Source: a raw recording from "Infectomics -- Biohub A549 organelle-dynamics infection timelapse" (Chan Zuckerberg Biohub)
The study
Live A549 human lung adenocarcinoma cells carrying fluorescent reporters were imaged over time in 3D on Mantis, a combined label-free and light-sheet microscope, in three conditions: uninfected, dengue virus (MOI 5) and Zika virus (MOI 5), with 81 fields per condition, one well each. The collection pairs label-free and fluorescence images of organelle dynamics during infection.

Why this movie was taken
It is one field of the Zika well (B4), not chosen for what it shows; it may be uneventful. Left: fluorescence, green = CAAX-mScarlet (plasma membrane), magenta = H2B-IFP (nucleus). Right: label-free phase of the same field, one plane. No channel reports which cells are infected. There are 11 frames, 120 min apart, from 5 to 25 h after infection (taking the archive's 'hours post perturbation' as the first frame); no virus addition is filmed. Scale 0.260 µm per pixel. Fluorescence is a projection that may not span the cells' whole depth, reduced in size, with gamma 0.7 and fixed contrast; the brightest parts can saturate. Bleaching, drift and focus are uncorrected. Fields of one well can overlap, so they are not independent replicates.

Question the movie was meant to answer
Do the shape, membrane, nuclei, number or phase appearance of cells in a Zika-exposed well change between 5 and 25 h, and if so how?

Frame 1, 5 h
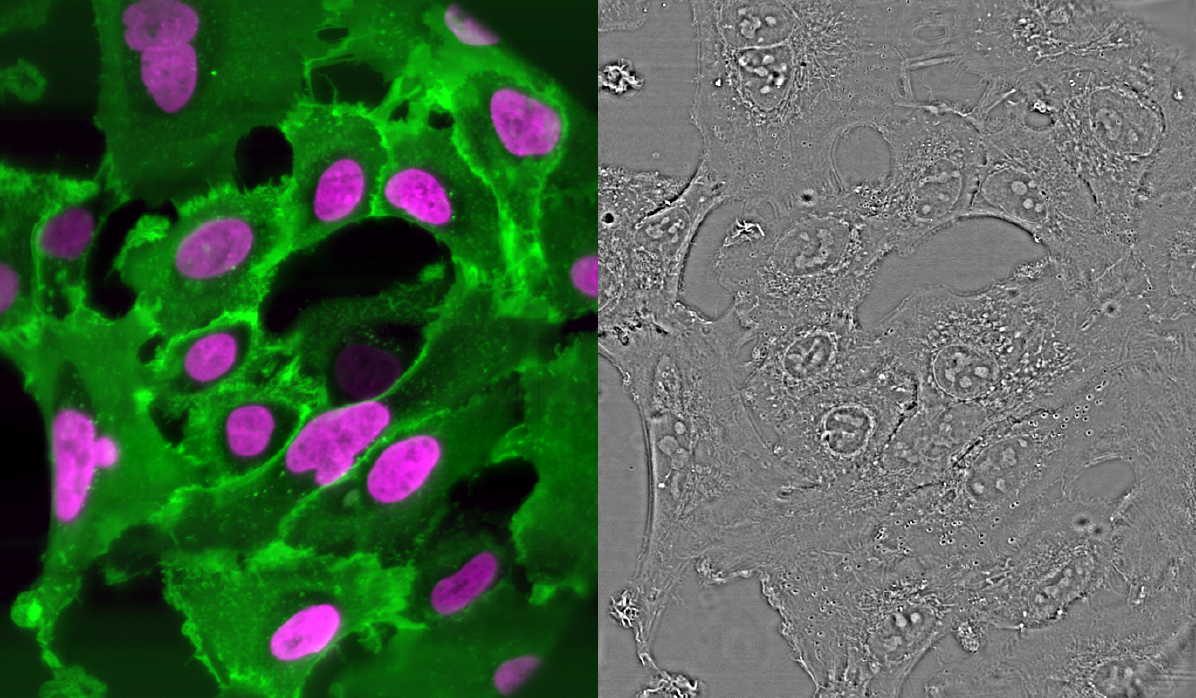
These A549 cells are a lung adenocarcinoma line growing as a loose epithelial sheet. CAAX-mScarlet is held in the plasma membrane by its lipid-modified tail, so it reports cell edges, folds and protrusions, while H2B-IFP marks chromatin. Label-free phase adds nucleoli and the granular cytoplasm of organelles and droplets. In other work, Zika virus enters by endocytosis and then replicates on remodelled ER membranes, sometimes followed by ER-derived vacuolation and death [PMC6971992]. The experiment asks whether such changes emerge by 25 h, although nothing here identifies infected cells.

At 5 h the cells are mostly flat, spread and adherent. They meet along membrane-rich borders that probably include overlapping edges and ruffles, extend fine spikes, and leave cell-free gaps where they could still spread. Nearly all visible nuclei look like interphase nuclei, with smooth chromatin and clear nucleoli, and none shows a mitotic figure. Nuclear size and H2B level vary; one nucleus is very dim yet well formed in phase, probably reflecting low reporter expression. A lobed nucleus, another with an attached bud, and two touching nuclei that seem to share one broad cell at the top probably reflect the genome instability common in tumour lines, so they are not evidence of infection. Granules cluster around many nuclei, but no large vacuoles or widespread rounding are evident, giving a largely healthy baseline.

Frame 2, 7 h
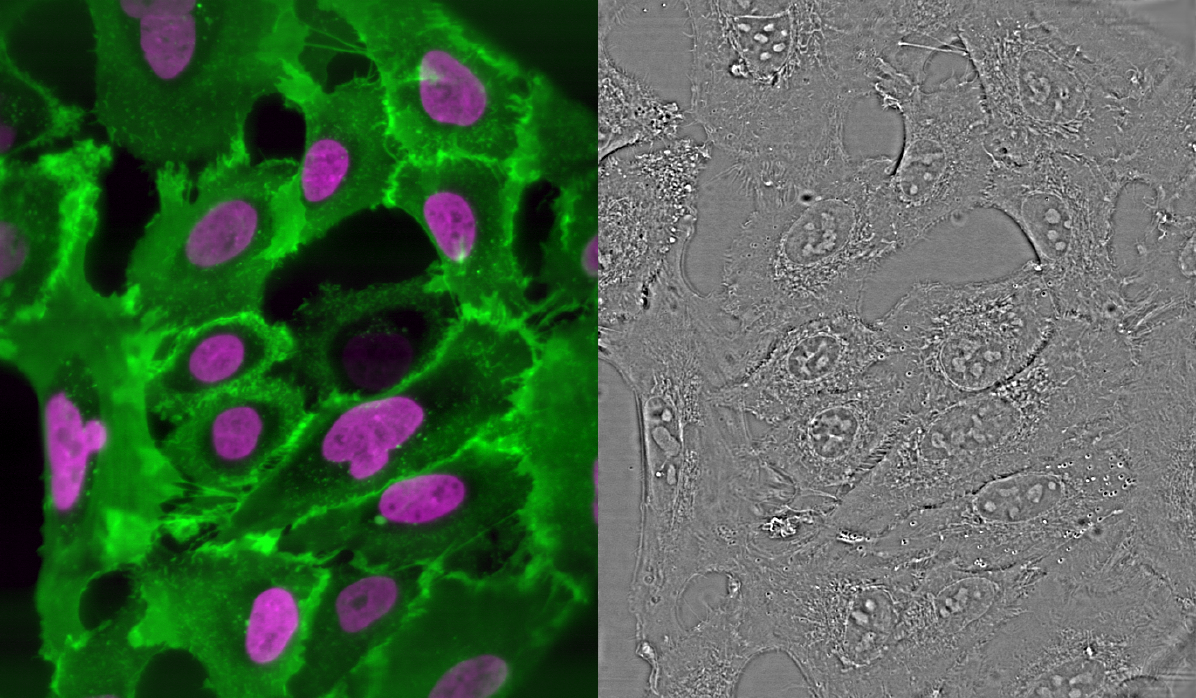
The cells spend these two hours migrating and reshaping their contacts rather than showing injury. The most mobile one, near the lower border, carries its nucleus more than one nuclear length toward its neighbour, and the nucleus changes from elongated to a fuller oval. The gap beside its old position is now largely covered by spread cytoplasm, probably through lamellipodial spreading by surrounding cells. Elsewhere cells pull apart: fine CAAX-mScarlet strands span the space between the lobed-nucleus cell and its neighbours, and similar ones cross a gap at the top. They are most likely retraction fibres, left where adhesions hold while the cell body withdraws.

The lobed and budded nuclei keep their shapes, supporting long-standing irregularity rather than breakdown. Nucleoli remain clear, and no cell is visibly dividing, rounded or strongly vacuolated. A very granular cell region at the left edge could be a differently positioned cell, so it is not evidence of infection. Motility alone cannot separate Zika's effect from normal A549 behaviour.

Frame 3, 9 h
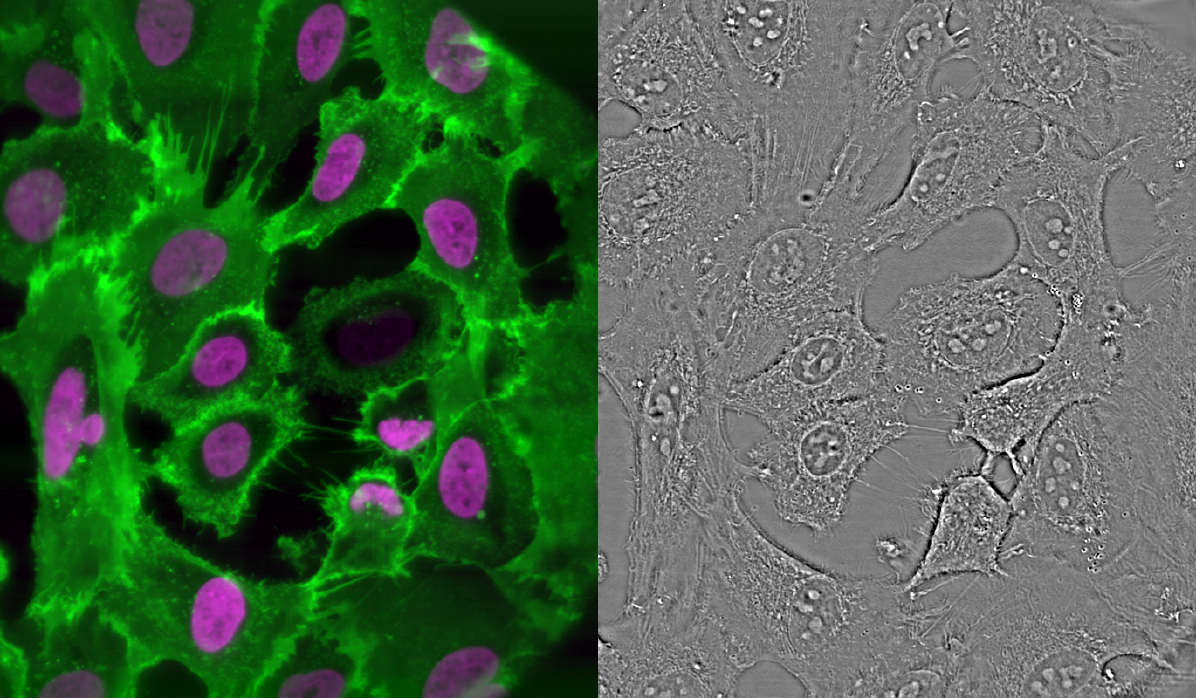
The cell with the lobed nucleus has most likely divided. Two small cells with compact, bright H2B crescents now sit where it lay, and the lobed nucleus is gone. The crescents' concave sides face away from each other, as expected when chromosomes have been drawn to opposite poles and are still decondensing. Phase shows no clear nucleoli in either, which fits telophase or very early G1. Rounding and anaphase fell between frames, so their timing is unknown.

Mitotic rounding probably pulled the broad mother cell away from its neighbours. That would explain the new gap and the fine CAAX-mScarlet strands on its borders, probably retraction fibres, while the daughters' ruffled edges suggest respreading. The mother's lobed nucleus therefore did not prevent chromosome separation, although accurate segregation cannot be judged.

The dim nucleus has become indented while keeping its nucleoli, probably a shape change as its cell moves. Other nuclei remain interphase, without widespread rounding or vacuolation. Division shows that this cell could still cycle, but not whether it was infected.

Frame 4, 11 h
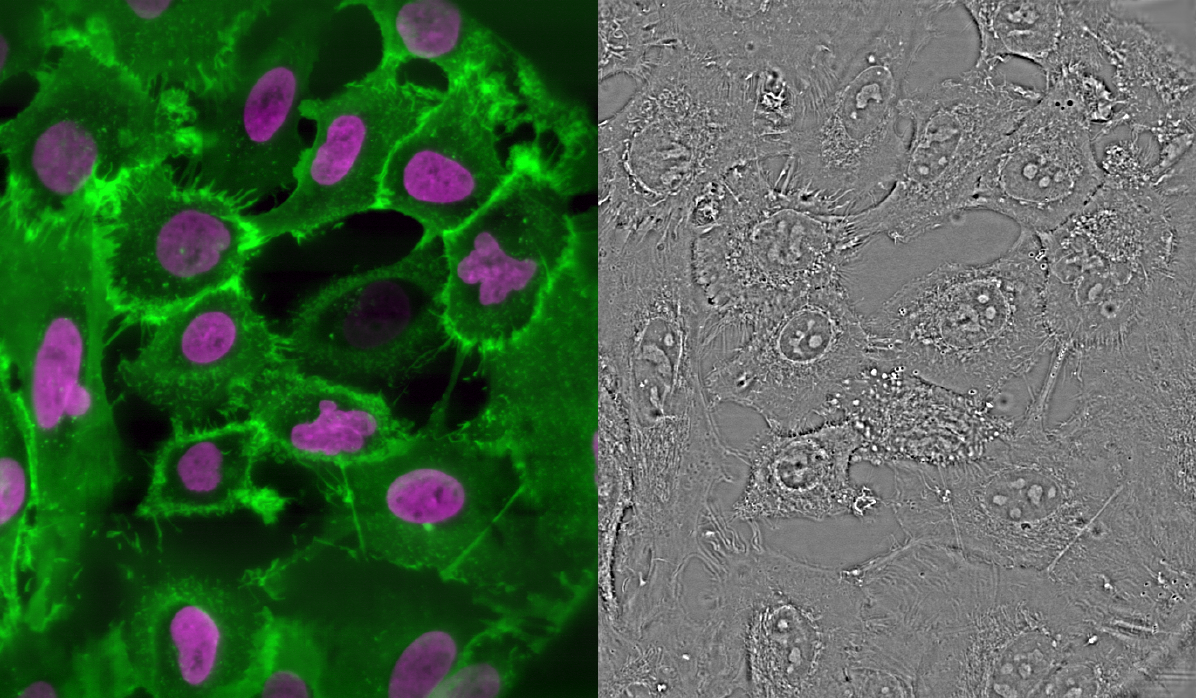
The division inferred at 9 h is now well supported: two separated cells with lobed nuclei have most likely grown out of the crescent pair. Their chromatin has expanded and the cells have spread, consistent with nuclear-envelope reassembly, decondensation and renewed adhesion in early G1. One daughter has moved past the dim-nucleus cell, leaving a thin membrane strand behind it, probably a retraction fibre. The other has wedged in beside the small cells and is packed with refractile granules, which could be vesicles or droplets. Because both daughters are lobed like their mother, the irregularity probably recurs as the nucleus re-forms, perhaps from chromosome imbalance or a weak lamina, rather than from infection.

Thin cytoplasm now covers part of the lower gap, while one small cell has drawn into an angular shape with a membrane-rich edge. Several compact, CAAX-rich clumps have appeared between cells; these may be ruffles, blebs or captured debris. No nucleus is fragmented, so they do not establish cell death or a viral effect.

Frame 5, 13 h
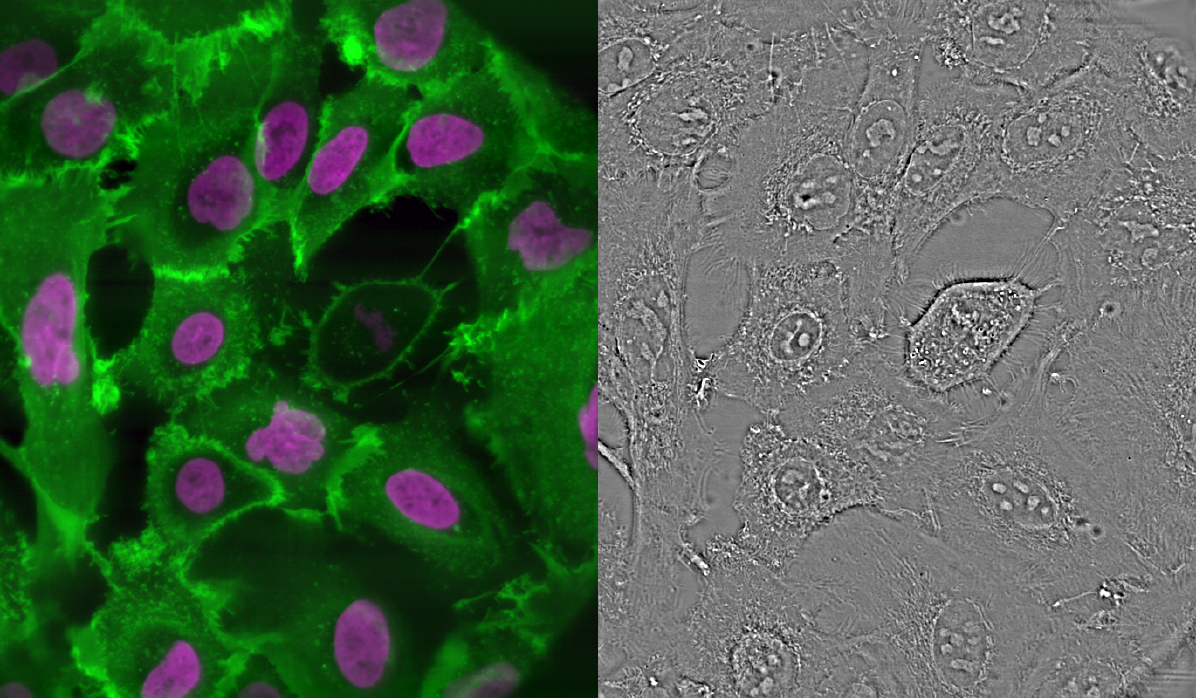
The dim-nucleus cell has entered mitosis. Its weak H2B signal has collapsed from a broad oval into a compact, ragged bar, while phase no longer shows its nucleoli or nuclear outline. Chromosomes have therefore condensed and the envelope has probably broken down, placing it around prometaphase or metaphase. The body has drawn in to a thick-edged oval, fringed by fine CAAX-mScarlet strands, probably retraction fibres that keep it anchored and guide respreading. An intact edge without blebs or chromatin fragments argues against apoptosis.

Both lobed daughters continue through early interphase: their nuclei look broader and their cells flatter, and the formerly granular one has lost most of its refractile granules. That granularity was therefore probably a transient feature of a compact post-mitotic cell. Meanwhile, the small angular cell has spread, and an upper cell has crept toward its neighbours, opening a gap behind it. Cycling and migration continue without a clear cytopathic effect, although infection remains unknown.

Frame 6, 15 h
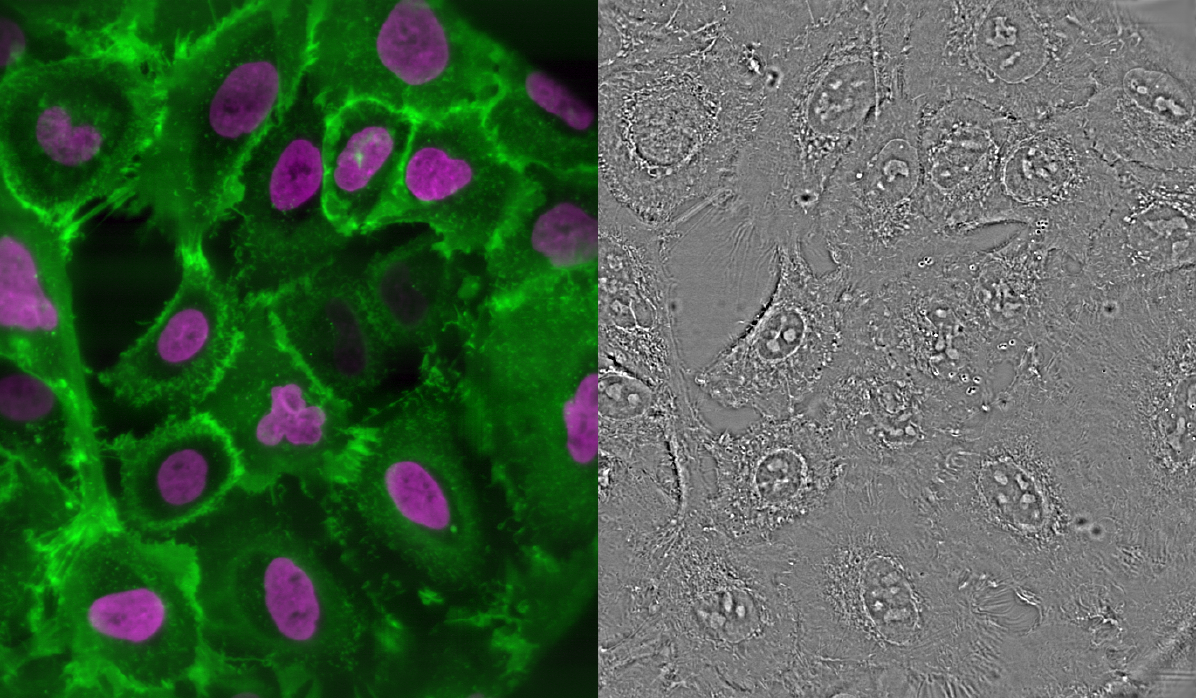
The dim-nucleus cell has completed division within these two hours. Two equally dim nuclei now lie side by side where its chromosome bar was, and phase shows nucleoli in each, so the envelopes have re-formed and both daughters are probably in early G1. They have already flattened, and together with their neighbours cover most of the gap the rounded mother left.

A third cell, at the upper left, has probably entered mitosis. Its H2B has drawn in from a broad disc of about 270 µm² to an irregular horseshoe of about 180 µm²; nucleoli have gone, and the cell has a thick CAAX-mScarlet edge with probable retraction fibres. This fits prometaphase, with chromosomes arranged around a forming spindle. Its H2B has not brightened, however, whereas the dim cell's nearly doubled on condensing, so this stage is less certain.

One lobed daughter's nucleus has become a deeper cloverleaf, while the other looks smoother, so their irregularity is not fixed. A neighbouring cell has probably migrated upward, leaving the small cell below stretched into a narrow membrane neck beside a widened gap. Continued division argues against widespread cell-cycle arrest in this field, whatever the infection status of these cells.

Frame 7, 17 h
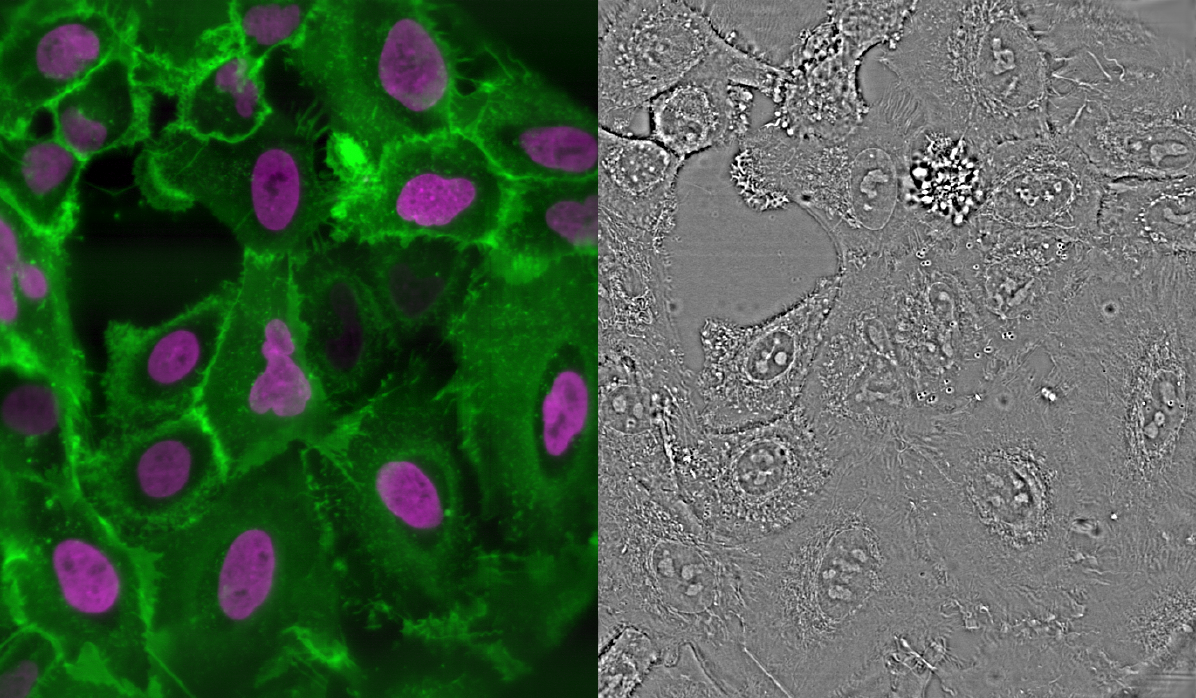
Division and possible cell loss now occur side by side. The upper-left cell has probably divided: its horseshoe of chromatin is gone, and two small cells with smaller nuclei lie where it was. One of them, thick-edged, still holds a wedge of chromatin against a round granular zone, so the same cell held in mitosis cannot be excluded. To its right, the broad cell's large interphase nucleus has also gone, and two small, uneven nuclei lie near its place in granular, refractile cells. They resemble a lobed daughter soon after division and are probably its daughters, although no mitosis was caught and they may have migrated in. The withdrawal here has roughly doubled the gap already open at 15 h.

Among the tightly packed upper cells, one nucleus has disappeared, and a compact CAAX-rich clump of refractile globules sits in its place. This is the first plausible cell death, with blebbing or fragmentation, but the clump shows almost no condensed H2B, which may have been lost or lie outside the projected depth. One such event cannot be assigned to Zika.

The cloverleaf-nucleus daughter has stretched upward, probably during migration, and its nucleus has become a pinched, elongated shape. Its small neighbour has lost its membrane neck and retracted from the gap.

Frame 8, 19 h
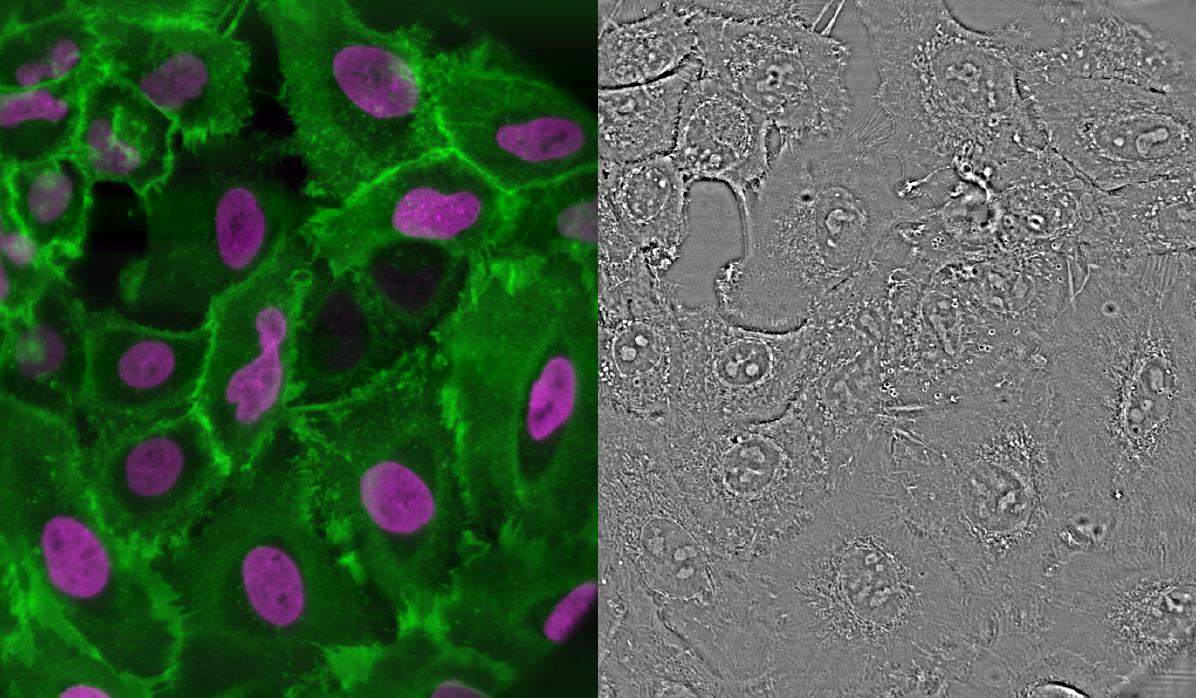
The sheet is closing its large upper-left gap by spreading and migration. The oval-nucleus cell beside it has moved in, and its thin, CAAX-poor lamella now covers much of the opening, while the small cell below has advanced to form a smooth border with it. Among the small granular cells to the upper left, one has flattened around an enlarged nucleus, as the lobed daughters did in early G1. Another stays compact, its wedge-shaped nucleus beside a round granular zone. The cells have moved too far in two hours to link each to a parent.

The refractile clump has collapsed to irregular remnants and its CAAX-rich mass has gone. Shedding or engulfment of a dying cell would explain this, strengthening the case for death, though not its cause. In the surviving cell beside it, the first few ring-like vesicles appear near the nucleus; they could hold engulfed debris or mark early vacuolation.

The former cloverleaf nucleus is now two lobes joined by a narrow neck, probably deformed by cell shape rather than dividing, since its chromatin is uncondensed. CAAX-mScarlet overlies several compact cells' nuclei; this could be dorsal folds or perinuclear endomembrane, and the projection cannot separate them. No new mitosis is evident, and vacuolation is not widespread.

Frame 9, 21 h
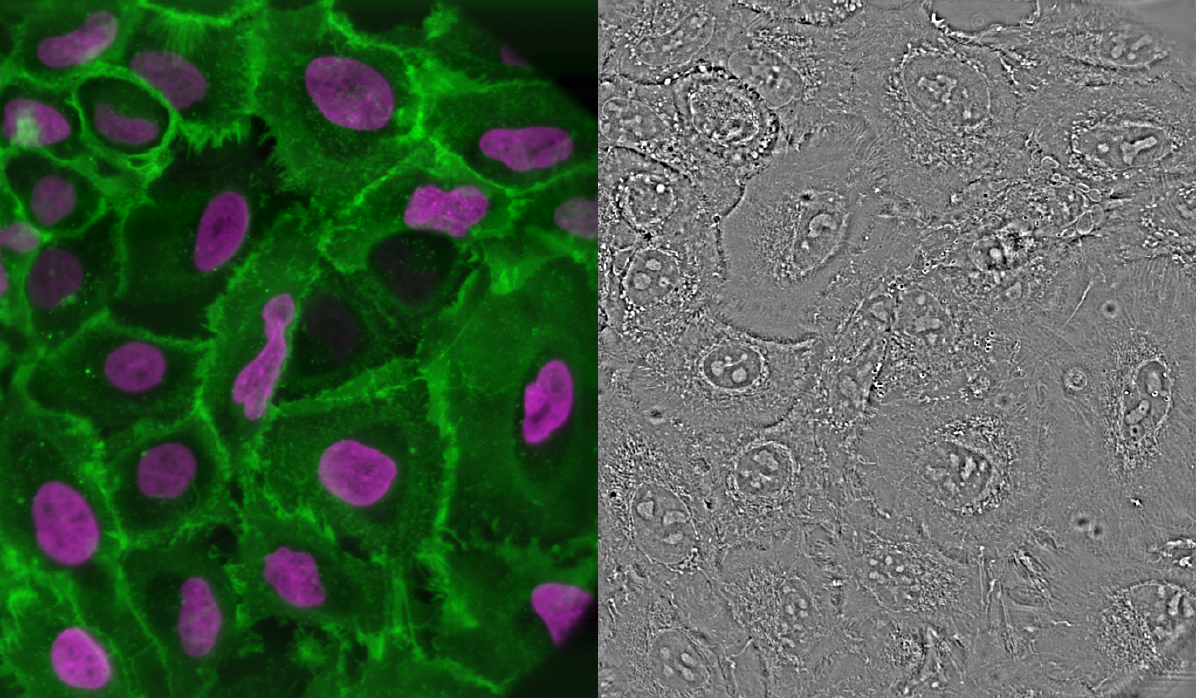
The sheet has closed its large upper-left gap. The oval-nucleus cell has pushed its thin lamella across to the cells on the left, and one of those has moved up beside it, so spreading and migration are sufficient here without division.

The broad cell in the lower field has most likely divided unseen. Its single large, smooth nucleus is replaced by two smaller, irregular ones, and phase shows several small nucleoli in each, as expected in early G1. A broken, membrane-rich border runs between them, so cytokinesis has at least begun, and the spiky edges and small gaps around the pair were probably left by mitotic rounding and respreading. Migration of a neighbour cannot be excluded.

One granular upper-left cell has rounded within a thick CAAX-mScarlet rim, and its nucleus is now a curved band. It could be in mitosis, but H2B is no brighter than before, so an indented interphase nucleus or early injury remains possible.

The two-lobed nucleus persists as an elongated form, supporting deformation rather than division. Beside the refractile remnants, ring-like vesicles have multiplied around the surviving neighbour's nucleus. That cell is vacuolating or holding engulfed material, but the change does not spread to the rest of the sheet.

